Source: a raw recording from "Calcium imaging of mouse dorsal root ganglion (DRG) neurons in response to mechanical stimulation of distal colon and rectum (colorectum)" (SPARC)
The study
The authors image dorsal root ganglia (DRG) kept ex vivo with the mouse colorectum attached, while the colorectum is distended, sheared by fluid flow or exposed to chemicals, to characterise its sensory neurons and locate them in the ganglia.

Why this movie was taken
It is one of many recordings across spinal levels and mice, not chosen for what it shows. It is a T12 ganglion from a male, 18.7 weeks, zymosan group. VGLUT2 sensory neurons express GCaMP6f (brighter when calcium rises). The stimulus, read from the file name, is mucosal shear; its timing is not recorded. Only a small share of a ganglion's neurons serve the colon. Top: widefield fluorescence, reduced in size. Bottom: same field, aligned, each spot's rise over baseline relative to its surroundings (black none, white 5%), lightly smoothed; it hides field-wide changes, and movement, focus shifts or debris can light it up. Rings or crescents there are probably dust. 175 frames, one in 12 of 2100, so brief events can be missed; no time stamps (complete recordings of this series last about 30 to 35 s). Scale unknown.

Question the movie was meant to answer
Do any neurons in this ganglion change calcium during the recording with colorectal mucosal shear, and if so which, when and for how long?

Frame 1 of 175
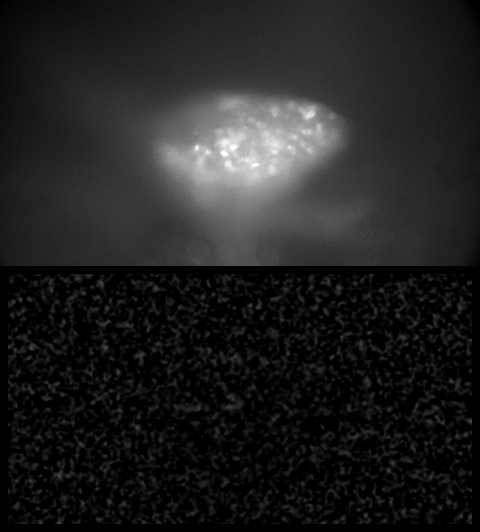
This T12 dorsal root ganglion holds the cell bodies of sensory neurons whose axons run one way to the periphery and the other into the spinal cord; here some of the peripheral axons still reach the attached colorectum. Flow shearing the mucosa should deform or chemically excite endings in the gut wall, and spikes travelling up the axon can invade the soma, open voltage-gated calcium channels and brighten GCaMP6f. Thoracolumbar colon afferents are known to travel in the splanchnic nerves (PMC6288476) and make up a small minority of such a ganglion, so one or a few responding cells would be a plausible result, as would none. In other work, intracolonic zymosan leaves colorectal afferents sensitised, which might lower their thresholds here.

At the start the ganglion appears to be at rest. Dozens of compact somata stand out against a hazy glow from deeper cells and axons, with dimmer nerve trunks leaving the ganglion. Their uneven brightness probably reflects reporter level, depth and resting calcium, so a bright cell is not necessarily a firing one. The change map shows only faint mottling inside and outside the ganglion, and its weak streaks across the left and central mid-ganglion lack the shape of a soma. No neuron is yet distinguishable as active.

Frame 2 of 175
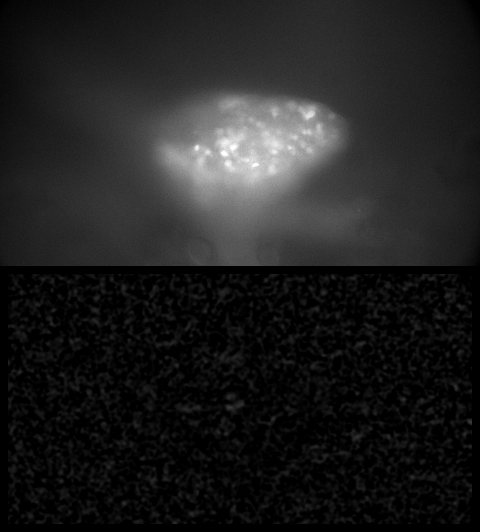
The ganglion still looks quiet: no soma has clearly brightened, and the bright and dim cells keep the same pattern. If the recording has this series' usual length, only about 0.2 s has passed. GCaMP6f can begin to report a burst of spikes in that time, so a strong volley reaching a soma should have begun to show, but weak or sparse firing could go undetected.

The faint streaks over the left and central mid-ganglion persist in the change map. Their persistence makes pure random noise less likely, but they remain far below the 5% white level and are curved segments wider than a soma rather than filled, soma-sized spots. They are probably the edges of dust shadows on the optics, exposed because the ganglion sits slightly off its usual position, so they say nothing about calcium. No response to shear can be claimed.

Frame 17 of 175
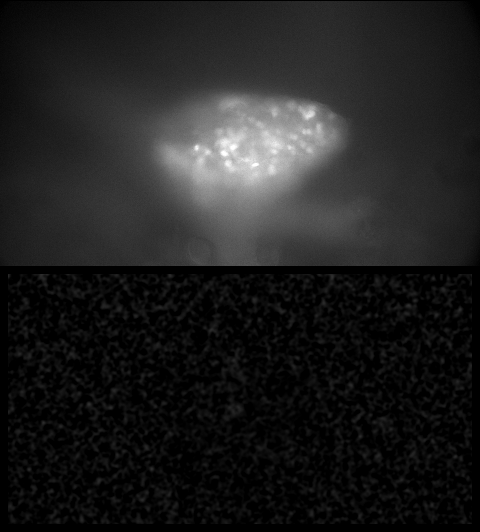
The ganglion remains at rest: over roughly 2.5 to 3 s, if the recording has the usual length, no soma brightens, and the bright and dim neurons keep the same pattern. Any strong volley arriving from the gut in this interval should have left a compact, cell-sized rise lasting several frames, and none appears. Either shear has not begun, or its afferents are not in this focal plane or fire too little to raise somatic calcium detectably.

The curved streaks over the central and left mid-ganglion persist through about frame 12, then fade almost into the background by frame 17. They fade as the ganglion makes a small shift around frames 15 to 17, which is what dust shadows should do when the tissue moves beneath them. They therefore report a slight movement of the preparation, not neurons falling silent, and nothing here shows a response beginning.

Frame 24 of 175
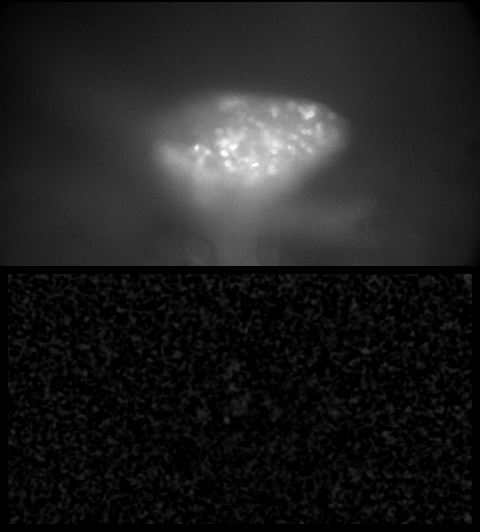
The ganglion is still essentially at rest, but one neuron now deserves watching. Over roughly another second, if the recording has the usual length, no soma visibly brightens in the fluorescence view. In the change map, however, a small compact spot emerges over one of the bright somata in the left-central cluster, faint around frames 22 to 23 and clearest at frame 24. Unlike the earlier elongated patches, it is about the size of a cell body, as expected if spikes were beginning to admit calcium into a single neuron.

The rise is only about 1%, barely above the surrounding mottling, and weak diffuse patches have returned nearby over other bright cells. A slight tissue or focus shift could therefore produce it, since bright somata exaggerate such shifts. A small calcium rise is possible; it would need to grow or persist in the same soma to count as activity. Without stimulus timing, it cannot be tied to shear.

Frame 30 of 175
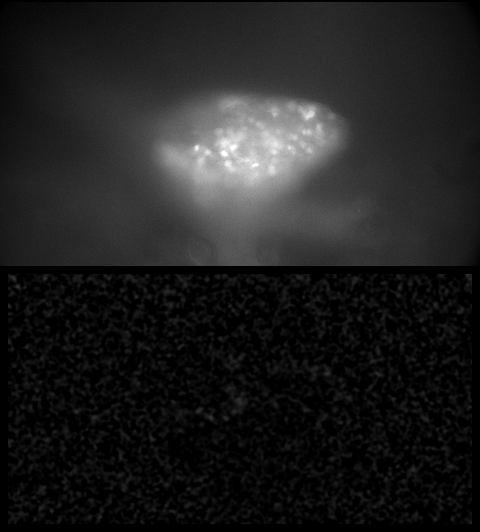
The ganglion still shows no convincing neuronal response, and the soma flagged at frame 24 has not behaved like a firing cell. Over roughly another second, if the recording has the usual length, its spot neither grows nor sharpens, and by frame 30 it is a weak, slightly elongated smear. A neuron receiving sustained spikes would be expected to accumulate calcium and hold a compact rise.

A neighbouring patch among the central bright somata becomes the more noticeable change around frames 25 to 28, then spreads and weakens by frame 30. Faint patches now also lie over several left-central cells and the somata toward the right shoulder of the ganglion. All remain around 1%, and no soma brightens in the fluorescence view. Weak, shifting changes across separate groups of bright cells fit slight tissue movement or refocusing better than selective activation of a few colon afferents. Small calcium fluctuations in the central cluster remain possible, but none can be attributed to shear.

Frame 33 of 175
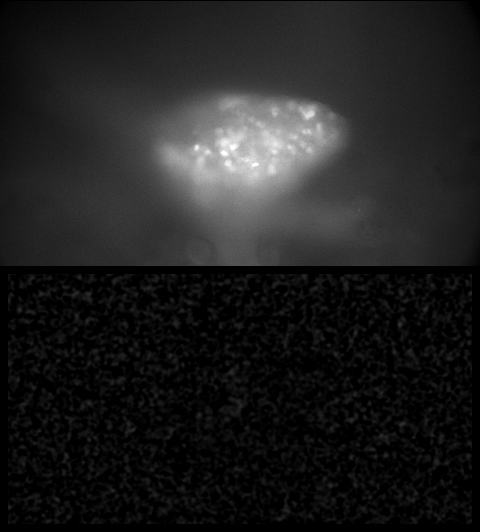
The ganglion returns to its resting pattern, with no neuron showing a sustained calcium rise. Over about half a second, if the recording has the usual length, the faint changes over the left-central somata and the right shoulder sink into the background mottling. Only a diffuse, curved remnant stays over the central bright cells at frame 33, and no soma brightens in the fluorescence view.

The soma flagged at frame 24 no longer stands out, so it did not meet the test of growing or persisting. The speed of the fading alone cannot exclude firing, because GCaMP6f can report a brief, small transient that decays within such a time. But separate groups of cells faded together without any reaching a clear peak, which better fits a slight shared shift in position or focus. No response to shear can be identified yet.

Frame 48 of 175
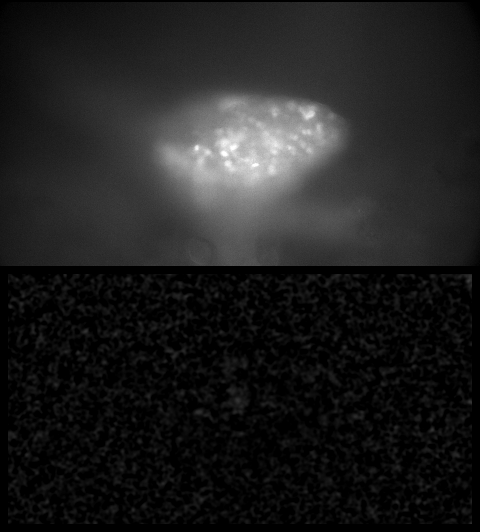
The ganglion stays at rest, with no neuron showing a convincing calcium rise. Over about 2.5 to 3 s, if the recording has the usual length, no soma brightens in the fluorescence view. The faint remnant over the central bright somata wavers, is almost lost in the background mottling near frame 43, then returns from about frame 45 and is a little clearer at frame 48.

This returning patch is still only around 1%. It is diffuse and spreads beyond a single soma, and a small elongated streak now accompanies it beside the bright cells at the left end of the cluster. Weak signals that recur around the brightest cells better fit small shared shifts in position or focus than spikes invading one colon afferent. A small calcium rise in a central neuron, or in deeper cells blurred by widefield imaging, remains possible if the patch sharpens and holds. So far nothing indicates that shear has recruited a visible neuron.

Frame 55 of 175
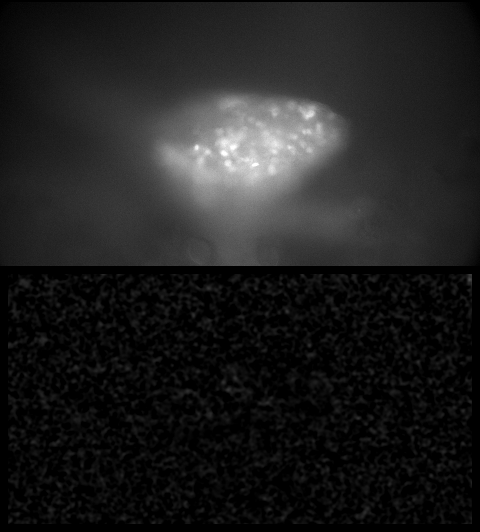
The ganglion remains at rest, and the central patch that returned around frame 45 has failed the test set for it: it never sharpens onto one soma and does not hold. Over a little more than a second, if the recording has the usual length, it breaks up around frames 50 to 51 and is largely lost by frame 53. By frame 55 only weak, scattered traces lie over the mid-ganglion cells, scarcely above the mottling outside the tissue, and the streak by the left-end cells no longer stands out. No soma brightens in the fluorescence view.

Loss of signal over about a second would also suit calcium clearing after a small transient, so timing alone cannot decide. The diffuse shape and the joint fading with the streak still favour a slight shift in position or focus. About a third of the recording has now passed without a visible neuron being convincingly recruited, although sparse firing or brief events between sampled frames could be missed.

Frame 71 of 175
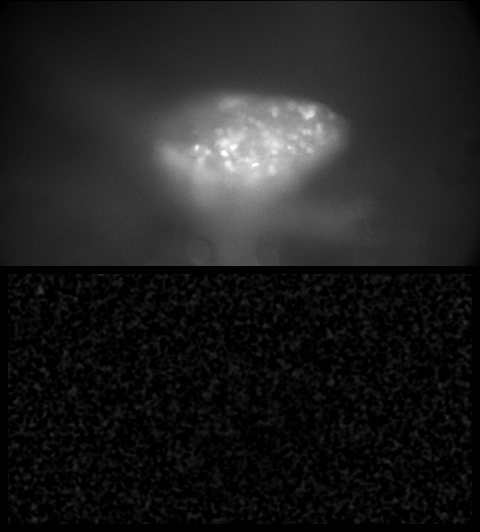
One neuron in the lower central ganglion probably fires briefly, the first compact calcium change in this recording. From about frame 61 a soma-sized spot appears among the central cells, peaks near 1% around frames 63 to 65 and is gone by about frame 69, lasting some 1.5 to 2 s if the recording has the usual length. The same spot brightens by about 1 to 1.5% in the unprocessed fluorescence. A rise and fall over a second or two fits one spike or a short burst letting calcium in and the soma then clearing it.

The arcs flickering over the central somata at the same time are wider than cells and are probably dust shadows shown up by a small shift of the ganglion. The spot differs from them: it is filled, round and has its own time course, fading while the arcs are still visible. It is nevertheless small and occurs once, so the cell is a weak candidate until it responds again.

By frame 71 the change map is almost flat. No other soma changes, so sustained, strong firing in any well-focused neuron is unlikely here. Whether shear caused the brief event cannot be told.

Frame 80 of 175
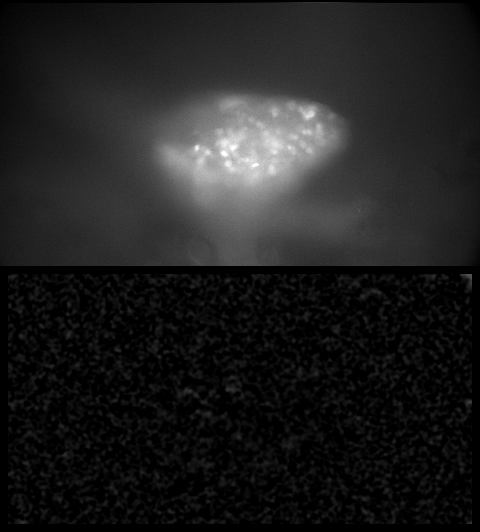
The ganglion stays at rest until nearly the end of this interval, then moves slightly, with no neuron convincingly recruited. Over roughly another 1.5 to 2 s, if the recording has the usual length, the somata keep their bright and dim pattern and the change map stays near background through frame 77. Weak traces return around frames 79 to 80 over the left-central cells and toward the upper left of the ganglion.

These traces are about 1% and form arcs broader than a soma rather than filling one, as an active afferent should. At frame 80 an arc and a corner patch also appear outside the tissue, and the aligned fluorescence view gains a thin blank strip at its upper edge. Together these show that the preparation shifted, by roughly a third of a soma's width at frame 80, and was realigned, so dust shadows fixed on the optics now light up as arcs. Flow or colorectal movement might have tugged the ganglion, but that is a guess and does not show that shear began.

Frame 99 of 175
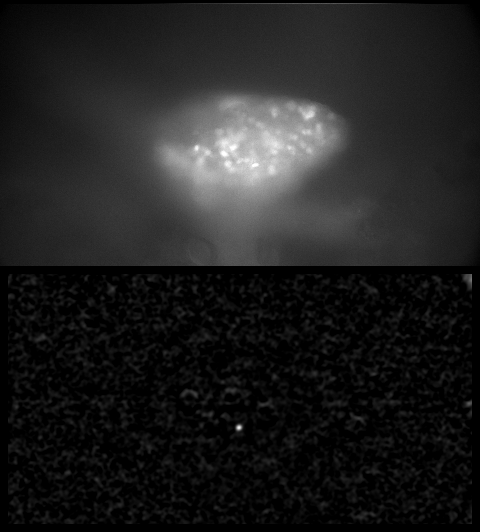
The neuron in the lower central part of the ganglion is now clearly active, the first convincing candidate in this recording. A compact, round rise the size of a soma appears at frames 81 to 82, on the cell that flickered around frame 64, stays in one place and climbs to near the 5% white level by frame 99, 3 to 3.5 s later if the recording has the usual length. It climbs in steps, rising to frame 84, pausing, and rising again around frames 89 to 91 and 98 to 99, which fits repeated spikes or bursts admitting calcium faster than the soma clears it. The cell is faintly visible in the fluorescence view by frame 99, about 5% above its resting level, where before it merged with the glow around it.

Arcs over the left-central somata strengthen around the same time; these are probably dust shadows, and show that the ganglion remains shifted. They stay weak while this cell keeps rising, so movement alone explains it poorly. The shift might mark the onset of flow, or tugging might have excited the axon directly; neither is established. The neuron is therefore a candidate shear-responsive colon afferent.

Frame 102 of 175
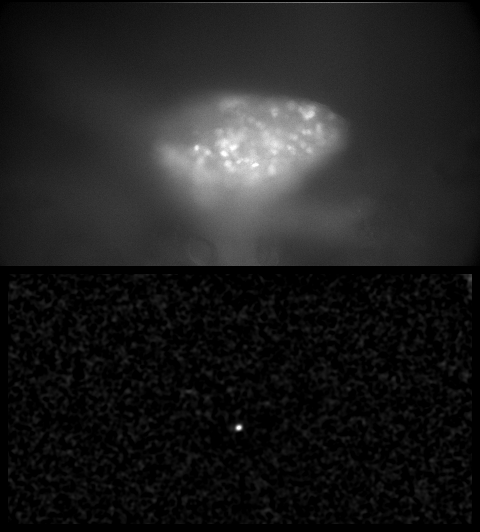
The candidate neuron in the lower central ganglion tops up its calcium once more and then levels off, and the case that it is truly firing is now stronger. Over about half a second, if the recording has the usual length, its compact signal reaches the 5% white level of the change map at frame 100 and stays there on the same soma. In the fluorescence itself, which has no such ceiling, the cell rises to nearly 7% above rest by frame 101 and is flat at frame 102.

Meanwhile the arcs over the left-central somata persist through frame 100, weaken at frame 101 and are nearly gone by frame 102, as the ganglion slides back to its baseline position. A movement artefact should have vanished with them, but this cell's signal holds. Spikes have therefore probably continued to invade this soma until about now, with calcium entry roughly matching clearance. No second neuron joins it, which suits sparse colon innervation at T12, but its link to shear remains unproven.

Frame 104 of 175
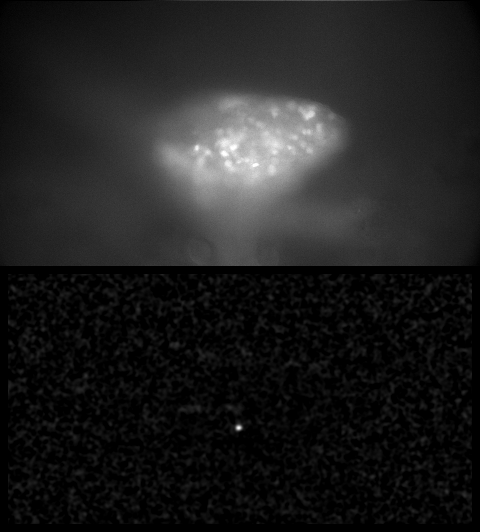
The active neuron in the lower central ganglion has passed a peak and is shedding calcium. Over about 0.4 s, if the recording has the usual length, its signal stays compact and on the same soma but drops off the 5% white level by frame 104, and in the fluorescence view the cell falls from nearly 7% to between 5 and 6% above rest. Calcium entry has therefore fallen below clearance, as it would if the axon's firing were slowing or pausing. The fall begins just after the ganglion slid back to its baseline position, so whatever displaced the preparation might also have been driving the ending; that is a guess from one coincidence. The cell is still well above rest, so the end of its response cannot be called yet.

Faint, elongated traces return over the central and left-central bright somata at frame 104. They are about 1% and spread across cells, so a small shift of the ganglion explains them better than recruitment of more afferents. Still only this one neuron is convincingly active, and its link to shear remains unproven.

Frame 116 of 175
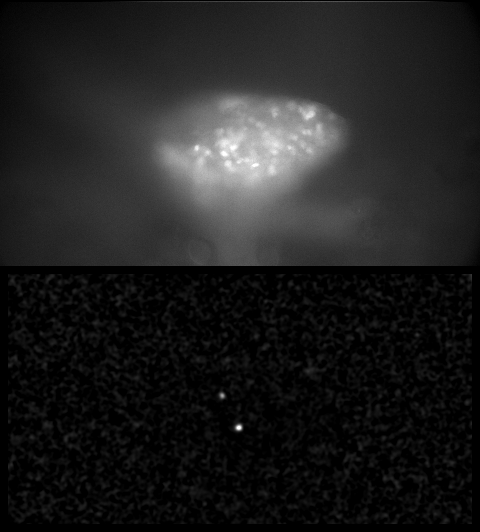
A second neuron has probably been recruited, while the first resumes loading calcium. Over roughly 2 s, if the recording has the usual length, the lower central neuron dims through frame 108 to about 4% above rest in the fluorescence itself, then recovers from frame 110 and by frame 116 is back at its earlier peak of about 7%. The dip begun at frame 103 was therefore a lull, not the end of its response; spike input probably slackened and then picked up again, as in irregular or bursting firing.

The new signal lies at the upper edge of the left-central cluster. It is only a trace at frames 109 to 112, then becomes a compact, soma-sized rise of about 3% by frames 114 to 116. The diffuse traces over other bright somata have gone, so a shared shift explains it poorly.

Its onset close to the first cell's recovery might reflect a common drive from the gut, such as shear, but the different start times could equally mean independent firing or different thresholds.

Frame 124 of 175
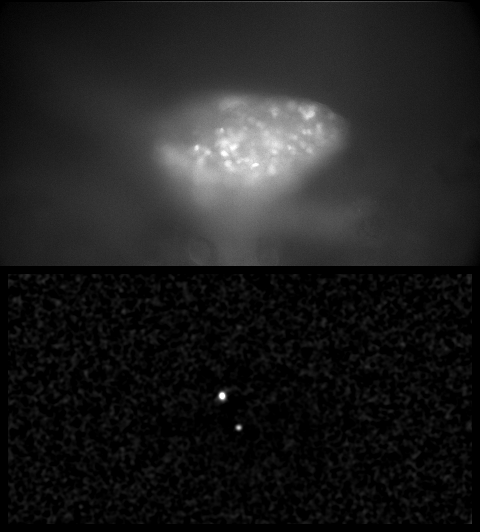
The second neuron, at the upper edge of the left-central cluster, is now firing strongly, while the lower central neuron is shedding calcium. Over about 1.5 s, if the recording has the usual length, the second cell's signal stays near 3% until frame 117, jumps to the 5% ceiling of the change map by frame 119, then broadens and holds. In the fluorescence itself the cell climbs from about 3.5% to 9.5% above rest between frames 117 and 122, then flattens. This step probably marks a fresh burst of spikes invading the soma, and the cell is now visibly brighter in the fluorescence view, so its recruitment is convincing.

The lower neuron falls from about 7% at frame 117 to under 5% by frame 122, then levels off to frame 124. Its spike input has probably slowed or paused, with pumps and buffers clearing calcium gradually; it recovered from an earlier lull, and the levelling suggests that its response may not be over.

Opposite changes in two compact somata argue against a shared shift or focus change. They also suggest separately timed firing, perhaps from endings at different gut sites or with different adaptation, but a link to shear remains unproven.

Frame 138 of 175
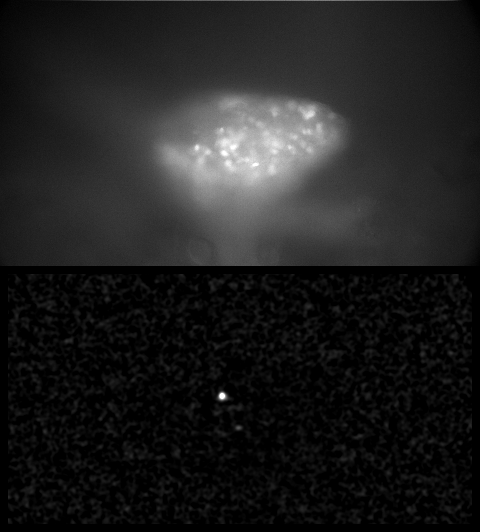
The two neurons have now separated clearly: the one at the upper edge of the left-central cluster keeps its calcium high, while the lower central neuron is returning to rest. Over about 2.5 s, if the recording has the usual length, the upper cell stays at the 5% ceiling of the change map. In the fluorescence itself it tops out at about 10% above rest around frames 126 to 131 and eases to about 9% by frame 138, so calcium is now starting to be cleared slightly faster than it enters. Continued, somewhat slower spiking is the likeliest way to keep it so high.

The lower cell makes a small third rebound at frames 125 to 127, probably a last short burst, then falls from about 5% to 2% above rest by frame 136 and pauses there. A halving in about a second or more is slow for GCaMP6f's own decay in many neurons, and the fall is uneven, so a few residual spikes or slow calcium clearance probably stretch it out. Its response appears to be ending, perhaps through adaptation or a weakening stimulus at its ending. No third neuron joins, and the link to shear remains unproven.

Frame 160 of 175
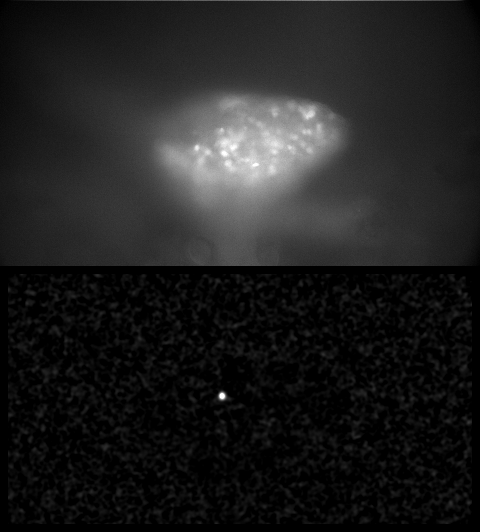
The neuron at the upper edge of the left-central cluster is now the only one clearly active, and its calcium sags and then recovers. Over roughly 4 s, if the recording has the usual length, it stays at the 5% ceiling of the change map, but its bright core shrinks to about frame 155 and widens again. In the fluorescence itself the cell falls from about 9% above rest to 7% around frames 151 to 155, then climbs to nearly 9% by frame 160. Neighbouring somata stay flat, so this is not a shared shift. Slow clearance of one early burst cannot explain the second climb; fresh spikes must be the likeliest cause, after a spell of slower firing.

The lower central neuron completes its return to rest: its remnant is barely traceable at frame 142 and lost by about frame 150, giving a response of about 12 to 14 s from frame 81. It does not recover again. The contrast suggests a still-driven afferent beside one that stopped, but ongoing spontaneous firing in the upper cell is also possible.

A faint, ragged patch far broader than a soma emerges from about frame 148 among the lower central somata. It could be blurred deeper tissue or a slow focus drift, and is not a third responder.

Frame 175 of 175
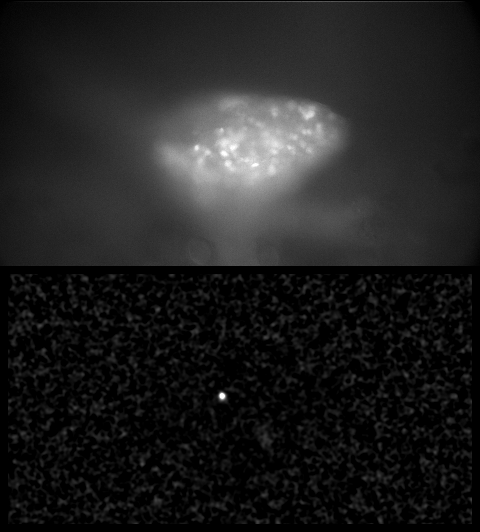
The neuron at the upper edge of the left-central cluster still holds its calcium high as the recording ends. Over roughly 2.5 to 3 s, if the recording has the usual length, it stays at the 5% ceiling of the change map, where it has been for about 10 to 11 s. In the fluorescence itself it sits at 8 to 9% above rest with no lasting decline, below its earlier peak of about 10%. Ongoing spiking remains the likeliest cause, but its recovery lies out of view.

The faint patch among the lower central somata wavers and strengthens, and is clearest near frame 173, still only about 1%. It covers at least five times the area of either responding soma and is ragged, and fine detail across the ganglion has softened slightly, so a slow focus drift or blurred deeper tissue explains it better than a third responder. The grainier frame 175 is noise, since tissue-free areas share it.

Overall, two neurons clearly changed calcium: the lower central one for about 12 to 14 s from frame 81 with a lull, after a brief flicker near frame 64, then this one from about frame 109 to the end. Sparse, late, staggered recruitment suits colon afferents driven by shear, but without stimulus timing, spontaneous firing cannot be excluded.

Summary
In this T12 ganglion, spikes from endings in the attached gut can travel up a sensory axon into the soma, where calcium enters and GCaMP6f brightens. Times assume the series' usual 30 to 35 s. For about the first 10 to 12 s (to frame 60) the ganglion was at rest; weak patches and arcs were most likely slight movement and dust. A lower central neuron then flickered by about 1% at frames 61 to 69, probably a spike or short burst. From frame 81 (about 14 to 16 s) it loaded calcium in steps to nearly 7% above rest at frame 101, sagged to 4% at frame 108, regained 7% by frame 117, made a small rebound near frame 126 and reached rest by about frame 150 (26 to 30 s). A second neuron, at the upper edge of the left-central cluster, began to rise near frame 109 (19 to 22 s), stepped up at frames 117 to 122, peaked near 10% around frames 126 to 131, sagged to 7% near frame 153, and climbed back to about 9%, where it stayed to the end. The second climb points to renewed spiking rather than slow clearance alone. The other visible neurons showed no convincing response.

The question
Yes, two neurons changed calcium. The lower central one was raised for 1.5 to 2 s around frame 64, then from frame 81 to about frame 150, roughly 12 to 14 s, with a lull near frame 108. The upper one was raised from about frame 109 to frame 175, at least 11 to 13 s, with its end unseen. Frame 116 shows both; frame 175 shows only the upper one. The diffuse patch late in the movie is not a convincing third responder.

The movie answers which, when and for how long only partly: brief, deep or weak events could be missed. It cannot show that shear caused the activity, because stimulus timing is missing and spontaneous firing is possible.

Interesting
1. Neither neuron responded in another recording of the same field, probably graded distension, although the ganglion moved in four growing bouts; a third neuron, silent here, did. Afferents that answer shear but not distension are classed as mucosal (PMC6513768), so these two may be mucosal afferents. Their silence while the ganglion moved more also argues against a movement artefact. Confidence is moderate, with one trial each. Repeated, time-stamped shear and distension would test it.

2. The lower neuron's climb began as the ganglion shifted (frames 79 to 81) and its lull as it slid back (frame 102), while the upper neuron began near the lower one's recovery. Changing force in the gut, coupling through satellite glia (increased after colonic inflammation in mice, PMC4602093) or chance could explain this. Mucosal afferents are usually silent at rest and fire brief bursts to light stroking (PMC6288476), so activity lasting over 10 s would need continuing flow or sensitisation. Confidence is low. Recording flow and pressure with the images, cutting the nerve to the gut and blocking gap junctions would separate these.

3. Neither responder is among the brightest somata at rest; the lower one barely differs from the glow around it until it fires. Resting brightness may therefore be a poor guide to colon afferents. Confidence is low to moderate, with only two cells. Retrograde tracing from the colon, compared with baseline brightness across ganglia, would test it.

